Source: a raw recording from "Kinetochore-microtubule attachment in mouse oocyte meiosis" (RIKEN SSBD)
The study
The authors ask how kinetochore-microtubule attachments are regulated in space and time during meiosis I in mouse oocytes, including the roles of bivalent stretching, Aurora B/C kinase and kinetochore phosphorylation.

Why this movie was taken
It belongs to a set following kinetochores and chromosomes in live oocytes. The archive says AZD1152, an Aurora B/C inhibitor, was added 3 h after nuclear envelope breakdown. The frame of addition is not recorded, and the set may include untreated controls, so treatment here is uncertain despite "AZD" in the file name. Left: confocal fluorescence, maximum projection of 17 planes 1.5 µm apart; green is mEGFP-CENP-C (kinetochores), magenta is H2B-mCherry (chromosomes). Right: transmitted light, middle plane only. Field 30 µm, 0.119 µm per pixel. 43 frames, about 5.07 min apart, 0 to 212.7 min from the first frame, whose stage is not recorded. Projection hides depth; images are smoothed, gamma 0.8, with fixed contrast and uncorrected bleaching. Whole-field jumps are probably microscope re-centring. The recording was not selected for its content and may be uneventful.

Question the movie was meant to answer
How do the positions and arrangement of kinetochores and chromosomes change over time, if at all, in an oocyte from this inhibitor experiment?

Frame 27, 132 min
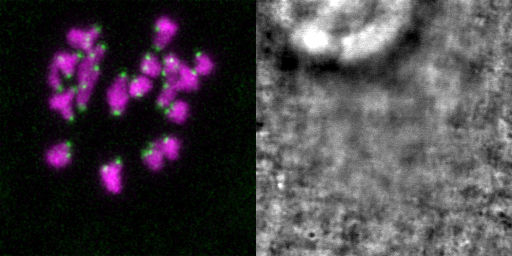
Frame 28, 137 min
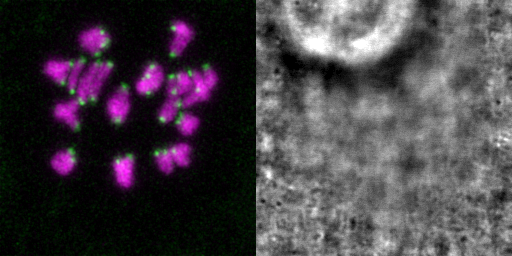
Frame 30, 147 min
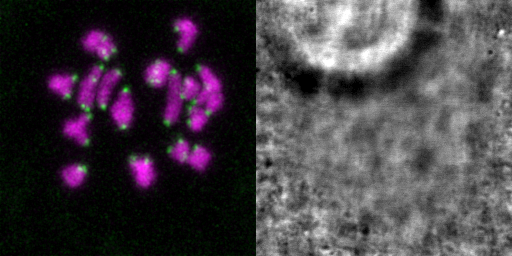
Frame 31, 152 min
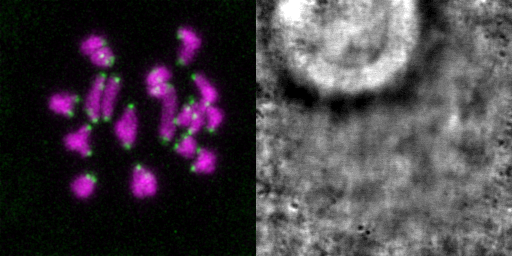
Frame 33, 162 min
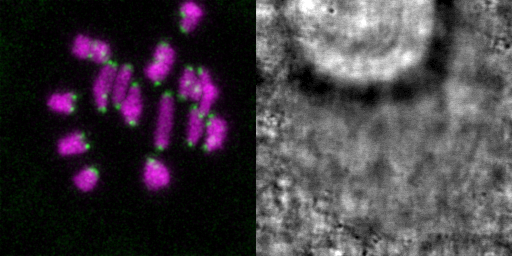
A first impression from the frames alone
A half-stretched bivalent holds its kinetochores about 3 µm apart for several frames, then loses the gap in one step. From about 132 to 152 min the two foci stay roughly 3-3.5 µm apart, lined up near the shared spindle axis, while the arms point sideways, as if the kinetochores were pulled toward opposite poles from the spindle edge. Between 152 and 157 min the gap falls to about 1.7 µm and stays short at 162 min, while the neighbouring stretched bivalents keep their length. Notes 12 recorded the narrowing but not the plateau and sudden drop. A plateau then collapse is what release of one kinetochore would look like, so this may be a single natural error-correction event before the expected inhibitor time. That cause is inference; the simplest rival is that the foci axis tipped toward the optical axis.

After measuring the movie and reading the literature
One half-stretched chromosome pair abruptly shortens in projection
In one living mouse egg, one chromosome pair at the spindle's edge looked pulled from both ends for about 20 minutes and then appeared about half as stretched one frame later; it may have lost its pull, as is known to happen, but the flattened images cannot exclude that it merely tilted.

What cannot be tested comes first. The claim that a kinetochore let go needs the distance in three dimensions and the microtubules; neither is available. These are maximum projections with planes 1.5 um apart, and the projection itself could have produced the drop.

In prometaphase I, homologous chromosomes must attach to opposite poles, and early attempts often fail. One chromosome pair at the left spindle edge looks like such an attempt. Its two kinetochores were 2.9-3.5 um apart from 132 to 152 min, then went from 3.06 to 1.66 um in one frame and stayed at 1.2-1.8 um. That is the largest shortening seen: 35 comparison steps have SD 0.51 um and minimum -1.08, although one lengthening reached +1.36. In the decisive frames both foci sit on one body; in frames 28-29 the upper one touches a neighbour. Start and fate cannot be followed.

Four of four inner stretched neighbours kept their length, so the spindle as a whole did not tip. The body's drawn-out tips became blunt and its outline more compact. I hoped chromatin area would separate relaxation from tilt. It does not do so well: the low-threshold change, 0.95, lies within the 0.73-0.95 range of a crude tilt model, and other outer bivalents keep their area while their gaps change.

Three of four outer bivalents with a clear gap narrowed around the same time, while the fourth lengthened. A regional change is therefore possible, but a general wave is not shown. The apparent repeat in L4 is no longer secure: the bivalent crosses a neighbour and the later body is larger. The count is one bivalent in one oocyte, with no secure repeat in three other movies.

My best account is a transient bipolar pull that ended, at about 0.5; detachment of one kinetochore, about 0.3, is inference; tilt is about 0.3. The event falls about 2 h after nuclear envelope breakdown as judged from the supplied frames, before the stated drug time, and says nothing about the inhibitor.

The kind of event is known. PMC3898714 states that many bivalents undergo one or more rounds of error correction before stable biorientation, citing live kinetochore tracking from 2011 and grasshopper work from 1969. The source abstract reports unstable correct attachments; the full paper could not be opened. Only this single time course is left as new, and the original stacks could settle it.

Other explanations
1. Axis tipped along z at constant 3D gap: about 0.3. For: projection; area change within the thick-body prediction. Against: blunt tips, neighbours' axis and length unchanged; not decisive.
2. Regional reorganisation of the spindle edge, relaxing or tilting several bivalents: about 0.3, overlapping both above. For: 3 of 4 gapped outer bivalents narrow in frames 30-33. Against: the fourth lengthens, the target's step is sharper.
3. Whole-spindle pitch: about 0.03; 4 of 4 inner bivalents keep length.
4. Foci of two bivalents: about 0.05; possible in 28-29, not in 30-32 by eye.
5. AZD1152 effect: about 0.03; chromatin compaction puts NEBD near 35-41 min (supplied frames), so the event is about 2 h after it, before the stated 3 h. Addition frame is not recorded.
6. Noise or re-centring: under 0.03; cannot alter a within-bivalent gap by 1.4 um.

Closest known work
Nearest opened: PMC3898714, which states 'Many bivalents undergo one or more rounds of error correction before they achieve stable biorientation', citing Kitajima, Ohsugi, Ellenberg 2011 (Cell 146:568; not found in the collection, a check, not opened) and Nicklas and Koch 1969. Same: failed attempts of bivalents in meiosis I. Left as new: only this one time course in projection.
PMC12457643 (opened): merotelic attachments favour the outer equator; cites Takenouchi 2024 that inner chromosomes stretch earlier. Same: edge location. Differs: no individual collapse in passages read.
PMC7363986 (opened): summarises unstable Aurora B/C-regulated attachments; vitrification study.
PMC12214816 (opened): early attachments are unstable and corrected; no individual collapse in passages read.
PMC6680117 (abstract only): attachment errors in meiosis II.

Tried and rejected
Misassigned foci: rejected for 30-35, open for 28-29. Saturation, repeated frames: rejected. Whole-spindle tilt: rejected. Tilt of this bivalent: NOT rejected; the area test does not discriminate well. L4 as a secure repeat: withdrawn after the area jump. A general relaxation of outer bivalents: weakened by the lengthening one. Focus brightness as a depth hint: peaks 168/147 then 129/155 and 114/208 at frames 31, 32, 33, not interpretable. Start and fate: not followable.

